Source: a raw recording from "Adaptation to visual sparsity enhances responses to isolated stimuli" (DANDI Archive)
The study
The authors image genetically targeted neurons of the motion-vision pathways in the optic lobe of living, head-fixed Drosophila by two-photon microscopy while the fly views light and dark patterns. They ask how ON (brightening) and OFF (darkening) pathway neurons adapt to stimulus sparsity, that is, whether contrast changes are rare and isolated or dense.

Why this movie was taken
It is one of many recordings, made to compare cell types. Here L3 lamina neurons, postsynaptic to photoreceptors, express GCaMP6f (brighter = more calcium) in a 2-7-day-old female (recorded genotype +;UASGC6f_+;0595_+). One optical plane. Top: fluorescence, background subtracted. Bottom: change from each pixel's clip median (grey none, white brighter, black dimmer). The clip is the first 59.69 s of a 15 min recording: 195 frames, each averaging 4 raw frames, about 0.31 s apart at the stated 13 frames/s (the file also carries a conflicting rate of 3). Averaging and smoothing hide faster or finer changes. Stimulus identity and times, scale and orientation are not recorded. Speckle is photon noise; paired black and white edges may be tissue motion, faint stripes stray stimulus light. Bleaching is uncorrected. The clip was not chosen for its content and may be uneventful.

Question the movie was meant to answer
Does calcium in L3 neurons change during visual stimulation, and if so when, where and in which direction?

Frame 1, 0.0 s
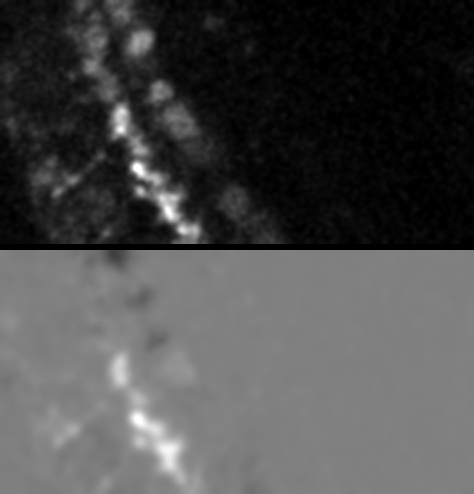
L3 neurons carry luminance information from the fly's eye into the medulla. In other work, light makes photoreceptors R1-R6 release histamine, which opens chloride channels on L3 and hyperpolarizes it. Darkening lifts that inhibition, so L3 depolarizes, calcium enters its terminal in medulla layer M3 [PMC5854465] and it releases transmitter, mainly onto OFF-pathway cells such as Tm9, for which the L3 input is described as cholinergic [PMC11450186]. Each visual column has one L3, so a row of terminals maps visual space, and L3 tends to hold its response while the dark lasts [PMC8967382]. The experiment asks whether GCaMP6f in these cells follows the stimulus, and how prior contrast alters that.

The beaded chain of swellings is probably a row of L3 terminals cut through neighbouring columns. The dimmer, rounder profiles running parallel could be cell bodies; L3's own lie in the lamina [PMC5854465], so beside a medullary row they may belong to other labelled cells. The thin process on the other side may belong to L3 or to an off-target neuron; this plane cannot settle either.

Calcium is already high in part of the row: the middle and lower swellings and, weakly, the thin process lie above their clip medians, while some upper round profiles lie slightly below. This may be a local response to darkening, but the stimulus is unknown, and later bleaching or tissue motion could contribute.

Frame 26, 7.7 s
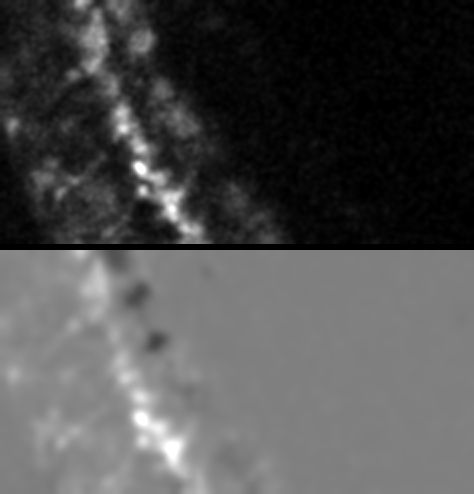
The L3 row holds high calcium for about 4 s, then begins to switch off and on. Its swellings brighten along the row, peak near 0.9 s and lose roughly a third to 60% of their excess by 4.0 s. They then fall abruptly to around median by 4.9 s, are high again from 5.2 to 6.2 s, drop by 6.8 s and rise once more at 7.4 s.

Photon grain in the empty field beside the tissue, which stray stimulus light would raise, suggests a cause. It jumps near 4.0 and 6.0 s, about 0.3 s or more before the midpoint of each fall, and drops near 5.1 and 7.2 s, just before each rise. The row is therefore probably high when the scene is dark and low when it is lit, as expected if returning light restores histamine inhibition and darkness relieves it. The slow wane falls within one dark period, so L3 probably adapts partly, although refocusing or bleaching could add to it.

The upper round profiles do not follow the row. They stay below median, dimmest near 6.8 s, and lose sharpness after 0.0 s, so a focal shift may contribute to the early upper gain.

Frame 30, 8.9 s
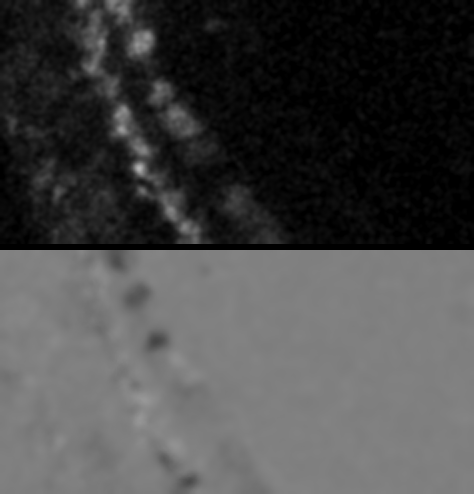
Calcium in the L3 row falls quickly along its whole length, as it did near 4.5 and 6.4 s. The swellings stay high until about 8.0 s, then dim through 8.3 and 8.6 s to near their medians by 8.9 s, with the lowest dropping below. This takes under a second, close to GCaMP6f's own decay, so calcium entry probably shut off abruptly. Brightening would do this: renewed histamine release would hyperpolarize L3 and close voltage-gated calcium channels in its terminals. The grain in the empty field rises near 8.1 s, before the row has half fallen, which supports a lit scene although the stimulus record is missing.

The thin process fades nearly in step with the row, so it may share its drive. The diffuse patch beside the lower row reaches median first, by 8.3 s, while the row is still well raised, so some neighbouring neurites clear calcium or adapt faster.

The upper round profiles do not fade; several grow crisper and remain below median. This argues against bleaching or an overall loss of light, but a focal shift may exaggerate the fall.

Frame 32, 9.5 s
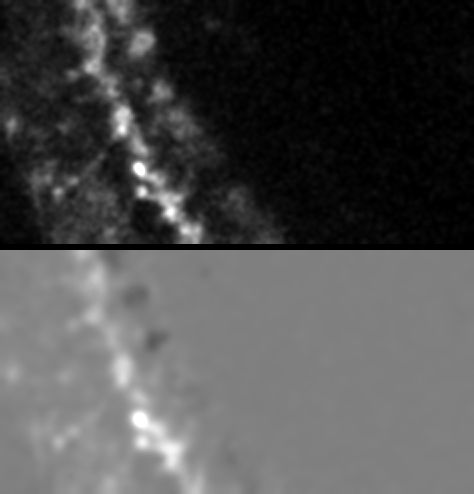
Calcium floods back into the L3 row almost as soon as it had drained. The swellings are already rising at 9.2 s, and by 9.5 s the whole row is well above its medians. Each part reaches half of its own gain at about 9.2 to 9.3 s, so no column clearly leads; the lower swellings only look earlier because they gain more. This fast, shared reversal suggests that the terminals' calcium channels reopened together, as renewed darkening would cause by cutting histamine release and letting L3 depolarize. The grain in the empty field falls at about 9.2 s, as expected if the screen went dark.

The thin process and small spots on its side of the row rise too, having faded with the row before. Repeated co-variation strengthens the case for shared drive, though not for cell identity.

The upper round profiles stay below median, and several blur as the process comes into view, so refocusing may add to the gain. The diffuse rise around the row is harder to explain by sharpening alone and favours a real calcium increase.

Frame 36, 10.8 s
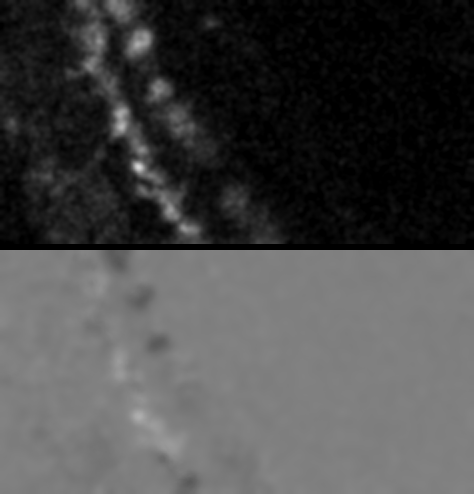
The L3 row holds high calcium for most of a second, then shuts down again. Its swellings stay bright from 9.5 to 10.2 s, then fall sharply through 10.5 s, and by 10.8 s the upper row is near its medians and the lowest swelling below. The middle swellings keep some excess, probably because they started highest and have more calcium left to clear.

A plateau with an abrupt end suits a terminal that stays depolarized through a dark period until light restores histamine inhibition. Four falls have now begun near 4.0, 6.2, 8.0 and 10.2 s, so a stimulus repeating about every 2 s is likely, and each follows a rise in the stray-light grain of the empty field.

The thin process is clearest at 9.8 s, a second faint one joins it below, and both fade with the row, which again suggests shared drive. The upper round profiles stay below median and sharpen slightly as the row dims. Small movement in depth may therefore accompany some cycles, but sideways shifts do not track them.

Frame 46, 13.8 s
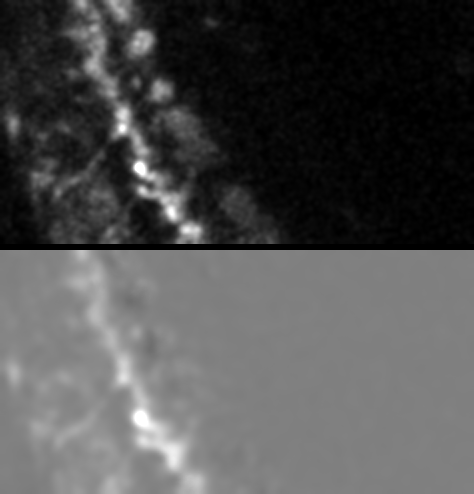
The L3 row runs through another full calcium cycle and begins the next, which strengthens the case for a repeating drive of about 2 s. Its swellings are high by 11.4 s, peak near 11.7 s, are still raised at 12.3 s and drop to their medians by 12.9 s, the lowest slightly below. They barely stir at 13.2 s, then are bright along the row by 13.8 s. Alternating dark and light, releasing and restoring histamine inhibition, would probably produce this. The stray-light grain steps up near 12.2 s and down near 13.2 s, just before the calcium does, which makes an internal rhythm or self-motion unlikely.

The round profiles help separate calcium from focus. At 13.2 s they look much as they did at 11.4 s, yet the row is dim; at 12.3 s they resemble their sharper 12.9 s state, yet the row is bright. Movement in depth cannot explain most of the swing.

The middle and lower swellings gain most, but all parts reach half of their own rise within about 0.1 s of 13.4 s, so the drive arrives nearly together. The thin process fades and returns with them, reaching the row at 13.8 s, though continuity is unproven.

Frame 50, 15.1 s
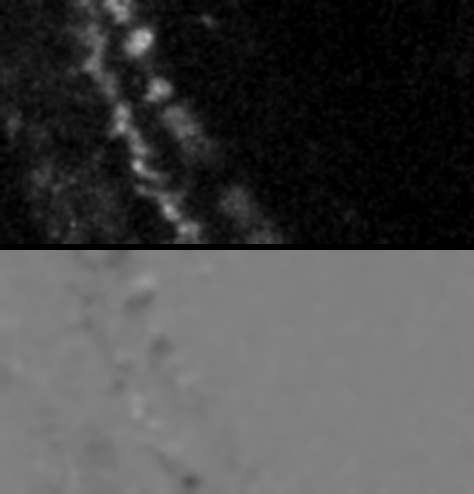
The L3 row shuts down for the sixth time, and the timing is regular. Its swellings stay bright through 14.2 s, dim along the whole row by 14.5 s, and are close to their medians by 15.1 s. Half-falls since 4.5 s have come about 2 s apart, and the short cycles peak at nearly the same height, so bleaching is negligible here. An alternating light-dark stimulus is the likeliest pacemaker: each brightening would restore histamine inhibition and close the terminals' calcium channels. The stray-light grain again rises, near 14.2 s, before the row falls; an internal rhythm would not do that.

The middle swellings, which started brightest, keep a small excess at 14.8 s after the upper row has reached median, as in the 10.8 s fall. This suits similar clearance from a higher starting level better than a later shut-off there.

The thin process and diffuse signal beside it fade too, while the round profiles keep most of their brightness. Paired edges on those profiles indicate slight tissue motion, so the lowest swelling's dip below median may not be calcium.

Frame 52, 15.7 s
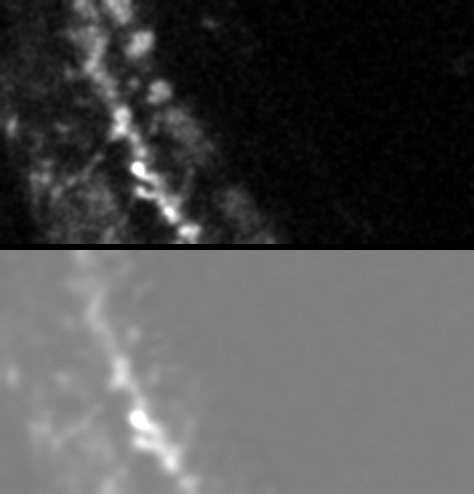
Calcium enters the L3 row again, on the schedule of the earlier cycles. The swellings sit near their medians at 15.1 s, are clearly raised along the row by 15.4 s and climb further by 15.7 s. Rises now recur about every 2 s, like the falls. This favours repeated darkening that relieves histamine inhibition, and the stray-light grain drops near 15.3 s as calcium starts to rise.

The upper row rises in the same frame as the middle and lower swellings, only more weakly. Unequal response strength, indicator level or focus would explain that gradient better than a dark edge reaching the lower columns first.

The thin process and diffuse signal rise with the row, but the diffuse signal gains little after 15.4 s while the swellings keep climbing, so it may include other, faster neurites. A fine branch emerges by 15.7 s from the lower row toward the round profiles, possibly an incoming L3 axon. Those profiles change little, so a general brightening is unlikely.

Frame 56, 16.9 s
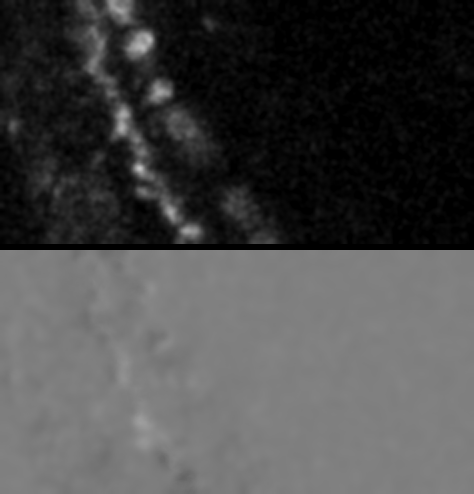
The L3 row completes its sixth short calcium cycle, again on time. Its swellings hold high through 16.0 s, ease slightly at 16.3 s, drop steeply by 16.6 s and are near their medians by 16.9 s, with only the middle ones keeping a small excess. High and low phases each last roughly a second, as about equal periods of dark and light would produce if L3 stays depolarized through each dark period. The stray-light grain alternates with the same spacing and opposite sign, which supports this, although the stimulus itself is not recorded.

The thin process meets a middle swelling at 16.0, 16.3 and 16.6 s, which strengthens the case for continuity. If the round profiles mark the outer side, though, it runs deeper than L3 terminals normally reach, so it may belong to an off-target neuron.

The diffuse patch beside the lower row is already well down at 16.3 s and below median by 16.6 s, while the row is still raised. It has switched off roughly 0.1 to 0.3 s before the row in each cycle, so it probably contains neurites with more transient responses.

The round profiles largely hold their brightness, so excitation light did not fail.

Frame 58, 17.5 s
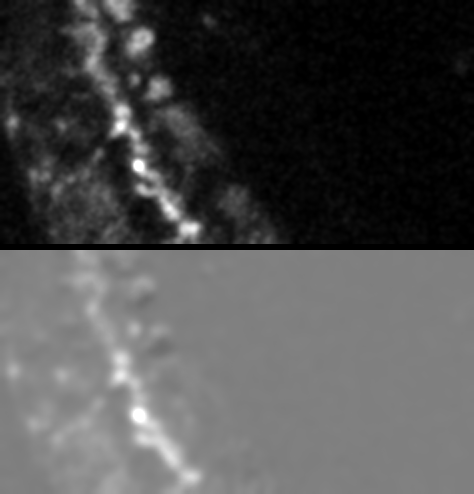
The L3 row refills with calcium for the next cycle, again about 2 s after the last rise. Its swellings rest at or near their medians through 17.2 s, then the whole row jumps well above them by 17.5 s, most strongly in the middle and lower terminals. Such a step within one averaged frame suggests that calcium channels opened abruptly and almost together across columns, as shared darkening would cause by cutting histamine release. Any order between columns shorter than 0.3 s is hidden, and the stimulus is still unrecorded.

Slight tissue motion is a poor explanation: paired edges on the round profiles already show displacement at 17.2 s, while the row is still dim. Some refocusing may still sharpen the rise.

The thin process and isolated spots rise too, and the fine branch from the lower row toward the round profiles reappears. Its return with high calcium fits an incoming L3 axon, though refocusing could also reveal it.

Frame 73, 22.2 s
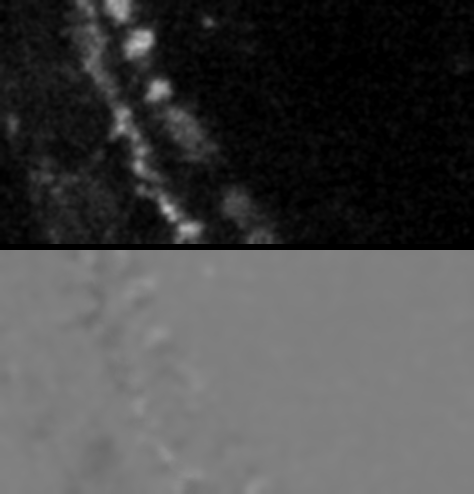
The L3 row breaks its 2 s rhythm and holds calcium high for about 4 s, as it did when the clip began. Its swellings show no dip at 19.1 s, when the short cycles would have put them near a low. Calcium only wanes slowly until 21.2 s, losing roughly a fifth of its excess in the brightest swelling and about half in the upper row. It then drops abruptly through 21.5 s to around median by 22.2 s, with parts of the upper row slightly below.

A longer dark period would explain this. The stray-light grain stays at its low, dark level throughout and steps up near 21.4 s, just before the row falls. L3 would stay depolarized while its response partly adapts, until returning light restores histamine inhibition. The slow wane resembles the one before 4.0 s and suggests that L3 carries both a sustained and a decaying component. Following a dark period twice as long as the cycle argues against an internal rhythm.

The round profiles persist, so bleaching is unlikely. The thin process still meets the middle swelling at 21.5 s, despite fading diffuse signal, which strengthens the case for continuity.

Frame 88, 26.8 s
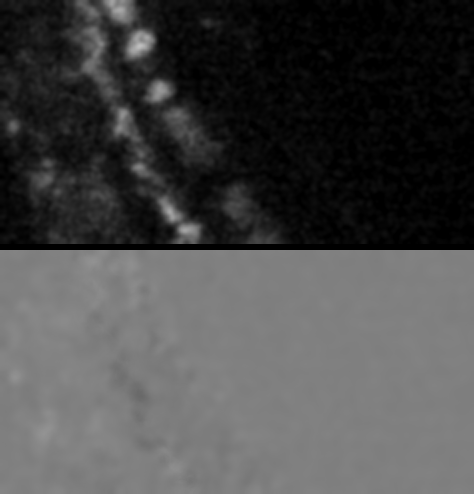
The L3 row stays at low calcium for about 4 s, a trough roughly as long as the preceding high. Its swellings slip below their medians by 22.8 s, stay there through 23.7, 24.6 and 25.2 s, and are no higher at 25.8 s; a very brief rise could be missed. Sustained light would explain this: continuing histamine release would hold L3 hyperpolarized and its calcium channels closed. Calcium shows no clear rebound within the trough, as expected of a cell that reports lasting luminance. Most of the earlier short lows only reached median, so clearance probably continues when inhibition lasts longer.

By 26.8 s calcium may be returning. The diffuse signal and spots beside the row rise slightly above median and the upper row recovers, but the middle swellings remain low. Earlier rises were strongest in those swellings, so refocusing or separate neurites could contribute. The upper round profiles are brighter than median for much of the trough, so bleaching or failing excitation cannot explain it, though a focal shift may deepen it.

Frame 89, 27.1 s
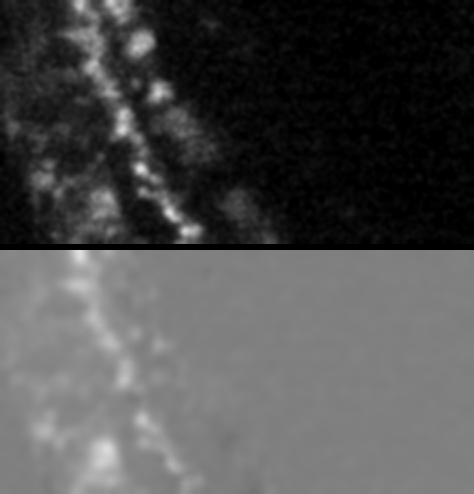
Calcium surges back into the L3 row, and the upper terminals start it. The upper row had already turned upward at 26.8 s while the middle swellings were still below median. By 27.1 s it stands about two thirds above median, near the height of its short-cycle peaks. The lower terminals, which gained far more in every earlier rise, have gained no more than the upper ones, and one middle stretch has barely begun. The columns therefore do not switch on together this time. A dark object or edge passing over the upper columns first would do this, lifting histamine inhibition so that each L3 depolarizes and opens its calcium channels in turn.

The stray-light grain stays at its lit level, unlike in the earlier cycles, so the whole screen probably did not darken. The stimulus itself remains unrecorded.

A compact patch beside the lower row also brightens strongly, ahead of the terminals next to it, as suits faster neurites. A new small spot and altered outlines among the otherwise steady round profiles indicate tissue movement, which may shape the pattern but hardly creates the order.

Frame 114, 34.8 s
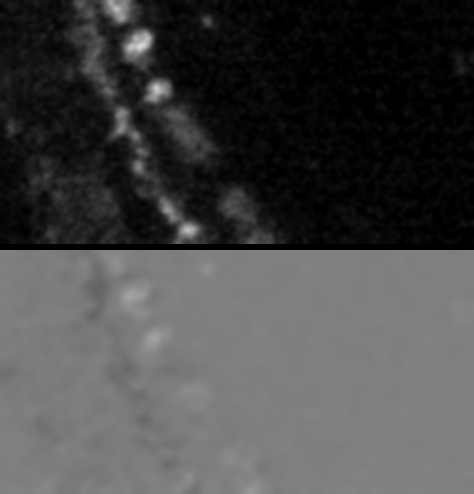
The L3 row completes a fast wave and settles into a low state lasting at least 5 s. The middle and lower terminals peak at 27.4 s, while the upper row is already easing, so calcium crossed from the upper to the lower columns in roughly 0.3 s. By 28.3 s most swellings are near their medians, with only the lowest slightly raised. They fall below by 29.5 s and stay at or below median through 34.8 s. A passing dark object over a lit background would explain this: each L3 loses histamine inhibition for somewhat under a second, then light restores it. A lasting dark edge would leave the row high, and the earlier 4 s high faded far more slowly.

The compact patch beside the lower row peaks at 27.1 s, before those terminals, and is largely faded by 28.3 s. It leads them here as it did in the short cycles, so it probably shares their drive but responds faster.

The upper round profiles dim at 29.5 s, then rise above median from about 31 s while the row stays low. They and a small outer spot probably come into better focus, though their own calcium could also rise. Refocusing may therefore deepen the trough, but bleaching cannot explain their gain.

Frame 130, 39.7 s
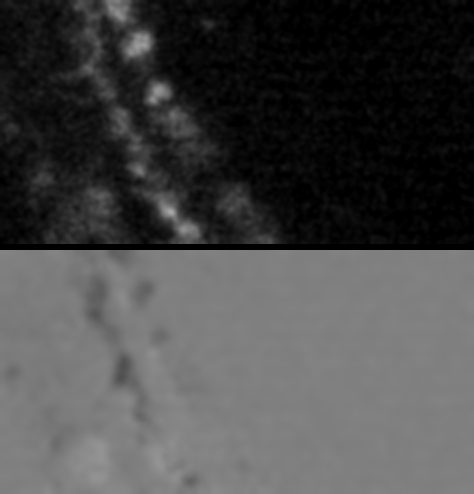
The L3 row stays in its low-calcium state, now about 11 s long, then dips further and begins to recover from its lower end. No frame shows a rise until 39.4 s. Prolonged light, holding L3 hyperpolarized through continued histamine release, would explain this. From about 38.5 to 39.4 s most of the row sinks, the middle and brightest swellings to around 40% below median. A brighter object reaching these columns could do that, because L3 calcium falls as luminance rises.

Focus is changing as well. The upper round profiles lose their excess around 37.2 to 38.2 s, develop paired edges and end slightly below median, while the row looks softer. That reversal supports refocusing over calcium as the cause of their earlier gain, and blurring may deepen the row's dip.

By 39.7 s the patch beside the lower row is above median, and the lower terminals have climbed back to it, while the middle and upper row stay down. Blurring would not raise one end alone, so this is probably the start of a response that reaches the lower columns first.

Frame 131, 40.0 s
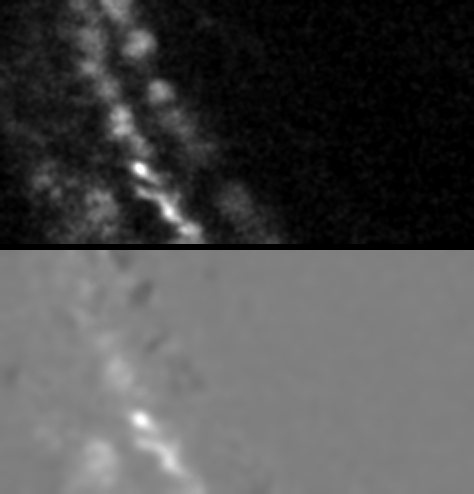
Calcium surges into the lower end of the L3 row, continuing the recovery that began there at 39.7 s. By 40.0 s the brightest and lower swellings are about double their medians or more, the middle ones are partly up and the upper row has barely started. Darkness therefore probably reaches the lower columns first, as a moving dark object or edge would cause by cutting histamine release and letting each L3 depolarize in turn. The stray-light grain stays at its lit level, so full-screen darkening is unlikely, though the stimulus remains unrecorded.

This order is opposite to that of the surge near 27 s, when the upper terminals started, so a fixed delay along the row cannot explain both. The long low left the terminals responsive.

Short oblique processes now stand out between and beside the lower terminals, probably axon or terminal branches filling with calcium, although refocusing may sharpen them. The round profiles stay slightly below median, so excitation light did not simply increase.

The patch beside the lower row climbs further, having started with the lower terminals at 39.7 s. That supports a drive shared with the row.

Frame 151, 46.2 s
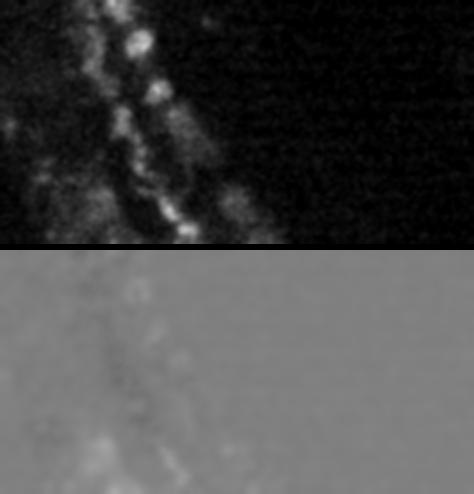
The L3 row finishes a fast wave, returns to low calcium, and starts another response. The upper terminals peak at 40.3 s as the lower ones fade, so calcium crossed from the lower to the upper columns in about 0.3 s. Most of the excess has gone by 40.9 s. The swellings are near median at 42.2 s, and all but the upper row lie below it from 43.1 to 45.2 s. A dark object passing over a lit background would produce this: histamine release resumes behind it, L3 hyperpolarizes and its calcium channels close. This wave ran opposite to the one near 27 s but equally fast.

At 46.2 s the patch beside the lower row and the lowest terminals rise, while the middle and upper row stay low. As at 39.7 s, this is probably the leading edge of a response entering from the lower columns. The patch rises most strongly at this moment, as suits neurites with faster responses.

The upper round profiles brighten gradually from 42.8 s and stay sharp, so slow refocusing continues, but it would not readily explain the abrupt fall by 40.9 s.

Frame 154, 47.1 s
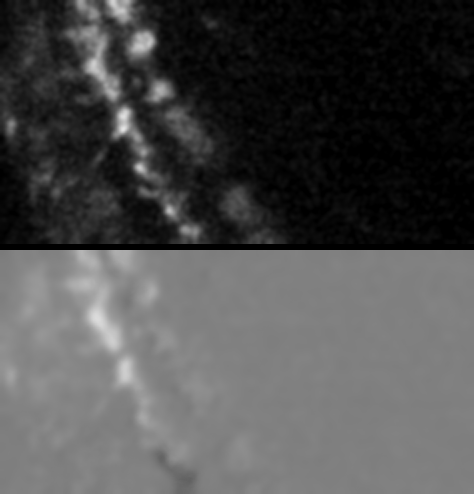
Calcium sweeps along the L3 row as a wave, passing from the lowest terminals to the upper ones in a little under a second. The lower swellings and the patch beside them peak near 46.5 s, the middle swellings near 46.8 s, and the upper row gains last, staying high at 47.1 s as the lowest terminals return to median or below. Neighbouring columns view neighbouring points in space, so a dark bar crossing the visual field probably releases each column from histamine inhibition in turn. A dark edge would leave the lower columns dark, and their calcium would probably stay up longer.

The row crossed faster near 27 and 40 s, in about 0.3 s against 0.8 s here. A slower or differently oriented object would explain this better than conduction along the row, which should keep one speed.

The neurites beside the row follow roughly the same order, and the thin process brightens near its middle swelling's peak, so they probably share its retinotopic drive. A slight sideways tissue shift may exaggerate the lowest terminals' final dip, but cannot create this ordered progression.

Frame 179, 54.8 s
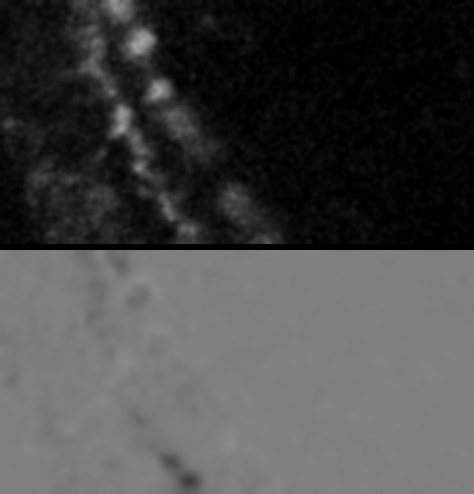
The L3 row finishes its wave and settles into another low-calcium state. The upper swellings, the last to respond, lose their excess by 48.3 s, so they too stay high for only about a second. The brief response along the row supports a passing dark object over an edge that leaves darkness behind: as light returns to each column, histamine release would hyperpolarize L3 and close its calcium channels. Most of the row then stays around or below median through 54.8 s, as under sustained light.

The lowest terminals settle much lower, about 45% below median, against about 25% below just before the wave, and hold that level. Their outlines persist and the tissue shows no lasting sideways shift, while terminals a little higher up stay close to median. Slow bleaching would not produce such a step at the wave's passage. Calcium probably stays lower there because those columns now see brighter light, though a very local change in focus remains possible.

The upper round profiles stay slightly above median until about 53.5 s, then blur, leaving dim centres and brighter rims at 54.8 s. Defocus therefore probably deepens the upper row's final dip.

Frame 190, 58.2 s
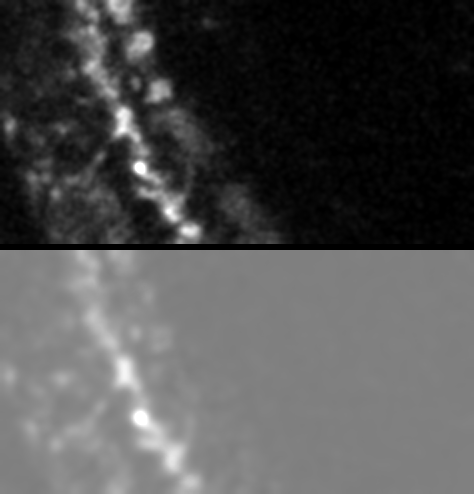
Calcium sweeps along the L3 row again, this time from the upper terminals to the lower ones in about 0.7 s. After the low deepens until 56.3 s, the upper row rises at 56.6 s, the middle swellings at 56.9 s and the lower ones at 57.2 s, while the lowest terminals peak only at 57.5 s. The upper row has by then fallen almost to median. A dark object crossing the visual field opposite to the preceding wave would lift histamine inhibition in this order. Reversed order and changed speed argue against a fixed conduction path or differing response speeds along the row.

By 58.2 s nearly the whole row is high. The stray-light grain drops to its dark level near 57.8 s, so broad darkening is likelier than a second dark object.

The patch beside the lower row peaks at 56.9 s, before the adjacent terminals, and has faded by 57.5 s. It also turned off before the row in every early cycle, so separate neurites with faster, more transient responses would explain its lead whichever way the wave runs; different columns remain possible. Paired edges on the round profiles at 56.6 s indicate tissue motion, which cannot explain this sequence.

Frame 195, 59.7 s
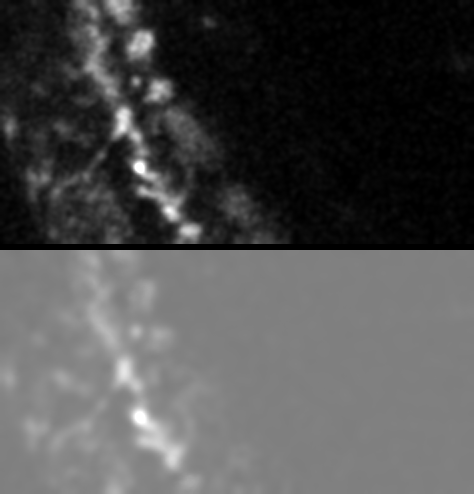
The L3 row holds its calcium high until the clip ends, waning only slowly. Almost every swelling is still well above median at 59.7 s, with a modest loss in the upper row and lowest terminal. The passing waves left each part of the row high for only about a second or less, so this plateau favours broad, lasting darkening over a second moving object. The stray-light grain stays at the low level it had during the early highs, as a dark screen would give. With histamine release low, L3 would stay depolarized and its terminals' calcium channels partly open, while slight adaptation or bleaching could produce the decline. The long high near 19 s waned in a similar way.

The thin process now runs unbroken from a middle swelling into the neurites beside the row, making continuity likelier, though its identity is still unsettled. The round profiles rise slightly and look crisp, so refocusing may help reveal it.

Calcium in the row therefore rises and falls repeatedly during this minute. Its broad switches follow the stray light with opposite sign, so they are probably visual OFF responses; the stimulus record is still needed to identify the moving waves.

